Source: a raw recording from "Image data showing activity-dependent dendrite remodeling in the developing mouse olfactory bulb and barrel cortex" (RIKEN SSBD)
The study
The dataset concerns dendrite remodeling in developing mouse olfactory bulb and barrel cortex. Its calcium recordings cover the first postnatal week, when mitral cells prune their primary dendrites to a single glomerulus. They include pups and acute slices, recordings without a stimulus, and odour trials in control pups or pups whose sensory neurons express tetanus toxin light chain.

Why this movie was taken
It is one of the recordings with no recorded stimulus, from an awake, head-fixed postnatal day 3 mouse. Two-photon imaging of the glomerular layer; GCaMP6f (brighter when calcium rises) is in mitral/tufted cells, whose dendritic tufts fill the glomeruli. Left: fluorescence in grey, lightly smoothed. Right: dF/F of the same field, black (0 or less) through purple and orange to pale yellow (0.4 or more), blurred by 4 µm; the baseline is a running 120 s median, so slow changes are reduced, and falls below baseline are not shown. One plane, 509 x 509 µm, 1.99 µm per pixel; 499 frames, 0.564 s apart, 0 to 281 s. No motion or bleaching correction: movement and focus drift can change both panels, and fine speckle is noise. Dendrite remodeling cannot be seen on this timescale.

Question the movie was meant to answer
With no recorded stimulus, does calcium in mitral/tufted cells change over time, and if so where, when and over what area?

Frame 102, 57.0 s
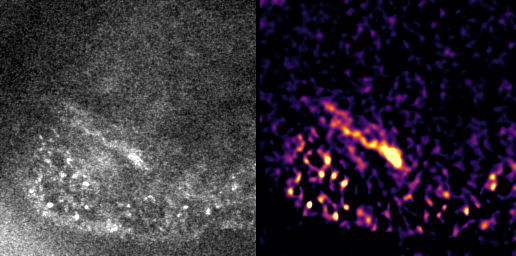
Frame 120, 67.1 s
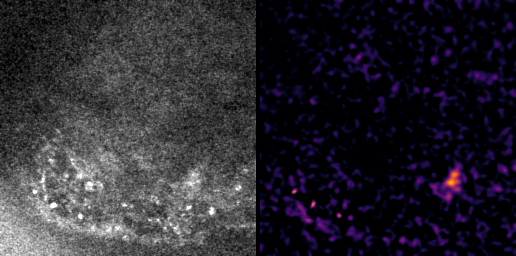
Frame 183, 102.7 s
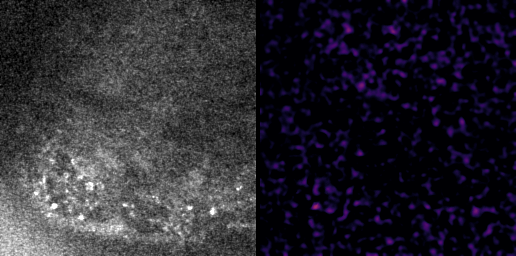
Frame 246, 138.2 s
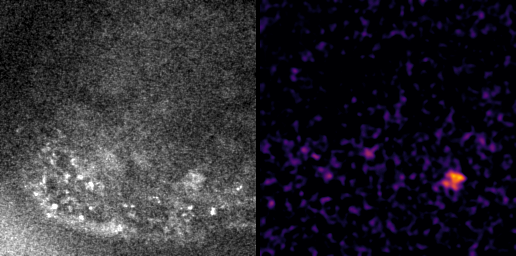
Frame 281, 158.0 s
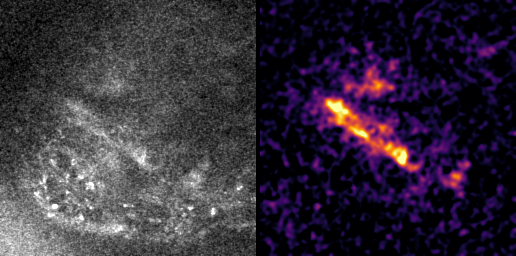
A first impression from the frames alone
Tissue moves to nearly the same second position twice, and almost the same band lights up at each onset. Seen in frames: at 57.0, 206.5 and 208.2 s the displaced bright profiles form nearly the same dF/F constellation, agreeing to about 2 µm in the close-ups by eye. So both episodes probably reach one alternative position. That conflicts with Note 12 if its 'the other way' meant opposite to the first episode. A full-length band of nearly the same shape appears at 57.0 and 206.5 s, but at 208.2 s, still displaced, only a small spot at its near end remains. A static shift therefore cannot make the band. Inference: a stereotyped movement (posture, swallow, sigh) may coincide with reafferent, airflow or arousal drive to these tufts. A brief axial excursion at onset could also bring a sharp dendrite into focus. There are only two episodes, and the band also fires without displacement.

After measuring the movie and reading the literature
Brain jerks and one glomerular band's flashes coincide
In one awake three-day-old mouse the imaged brain surface jumped sideways twice by almost the same amount, and both times (2 of 2) one elongated patch of output-neuron dendrites, which also flashes often without any jump, lit up strongly within about a second; this is more than chance predicts in this one movie, but the cause is untested.

What cannot be tested comes first. The movie has no pup video, breathing trace or calcium-insensitive label, 0.56 s frames cannot order movement and firing, and neither other movie contains such a jerk. Cause is therefore untested, and everything below concerns one pup.

Mitral and tufted cell dendrites in this postnatal day 3 mouse flash in compact, glomerulus-like domains. One elongated domain, the 'band', peaks 54 times in 281 s. Do its flashes at two tissue displacements mean anything?

The displacements are real and alike. The field jumps left by 8-10 um relative to its previous rest position at 56.4 and 206.4 s, held for about 4 and 10 s, each preceded by a small rightward jump and followed by leftward creep. In-plane the two held positions agree within 1.5 um, and slow drift accounts for that. The focal planes differ (r 0.80 between episodes, 0.94 within one), so 'nearly the same second position' holds laterally and only roughly in depth.

The band flash is calcium rather than displacement. It rises 68% and 85% above the still-displaced plateau and then vanishes while the tissue stays displaced. Unregistered pixels give the same transient, so registration, the running baseline and the display did not make it, and frames were not averaged or projected. In episode 2 the plane at the flash is already the held plane, which argues against a brief refocus. Its shape is ordinary for this domain: several movement-free flashes match it better. The lower bright dots last as long as the displacement and are misregistration.

Is it luck? The band flashed strongly at 2 of 2 large onsets (p=0.002; 0.008 after correcting for five domains). Of seven abrupt jerks, six are followed by a band peak within two frames, against 22% expected, and flanking windows are flat; corrected over domains and thresholds, p=0.004. Against this, four of the seven jerks belong to the two episodes; without the two large onsets p=0.048; outside the episodes at the loosest threshold 3 of 7, p=0.098. One of two returns has no flash, speed has no graded relation (r=0.01), and 32 of 38 band peaks have no jerk. I put a real association at about 55% and movement-related drive at about 30%.

The source paper was not accessible. The nearest paper I opened, the senior author's review PMC11873734, describes glomerulus-specific firing from P3, generated within the bulb and independent of sniffing; the passages read do not mention movement. Movement-locked infant activity is known elsewhere in the brain. What is left as new is a timing coincidence in one movie, worth testing with simultaneous video of the pup.

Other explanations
1) Chance overlap of a domain that peaks every ~4 s with two jerks: about 40%. For: high event rate, finding chosen by eye, 3 of 7 and p=0.098 outside the episodes. Against: corrected circular-shift p=0.008 for the two onsets and 0.004 over jerk thresholds, flanking windows flat.
2) Brief axial excursion bringing a sharp dendrite into focus: about 5-8%. For: the plane does change in both episodes, and there is no z-stack or second label. Against: frame 367 already matches the held plane (r 0.90 against 0.89-0.93), and frames 101-103 come close (0.88 against 0.92-0.94, whose averages contain themselves), yet the band is gone 1-3 frames later in that plane; the same shape appears with no movement.
3) Static shift, baseline, registration or display artefact: excluded for the band at the size seen. dF/F against the displaced plateau is 0.68 and 0.85, and unregistered grey pixels give 0.48 and 0.70. It does explain the lower-field bright dots, which last as long as the displacement.
4) Neural event first, movement second, or one shared arousal event: cannot be separated at 0.564 s per frame; the tuft flash in frame 366, at only +1 px, fits either order.

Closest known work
NEAREST OPENED: PMC11873734. Same: awake neonatal in vivo GCaMP6f imaging, P3 and later, domain-like spontaneous firing. Differs: described as generated within the bulb and independent of sniffing; no relation to movement in the passages read. Left as new: only the timing coincidence between jerks and one domain, in one movie.
PMC6354964 (opened at matching passages): neonatal bulb at P8-10 has respiration-related 2-4 Hz activity and theta bursts. Differs: electrophysiology, older, no movement-locked glomerular event in the passages read.
PMC4995095 (opened at matching passages) and PMC6281370 (abstract only): infant-rat twitches trigger reafferent and corollary-discharge activity; wake movements largely gated. Differs: cuneate and precerebellar nuclei, not the bulb.
PMC10410114 (opened at matching passages): review of early olfactory circuits; no movement-locked bulb activity in those passages.
PMC7318612 (abstract only): axial motion artefacts tied to motor behaviour in awake imaging, the known kind for the displacement.
PMC13116878 (abstract only): basal glomerular activity in awake mice driven by cholinergic input and airflow and dependent on brain state; a possible route, not described there as neonatal or jerk-locked.

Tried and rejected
A first registration call failed on an unsupported argument. Misplaced seeds gave poor maps and were moved. The first registration included rows near the band, so brightness might have shifted it; repeated on rows 192-242 the jerks remained, and an unregistered wide region gave the same result. Graded speed relation: none, r=0.01. Enrichment of peaks while displaced: none, 2 against 2.4 expected. The two band events being specially alike: rejected, 80th percentile. A tuft-band-top sequence special to movement: not supported. Jerks outside the episodes at the loosest threshold: p=0.098, not significant.

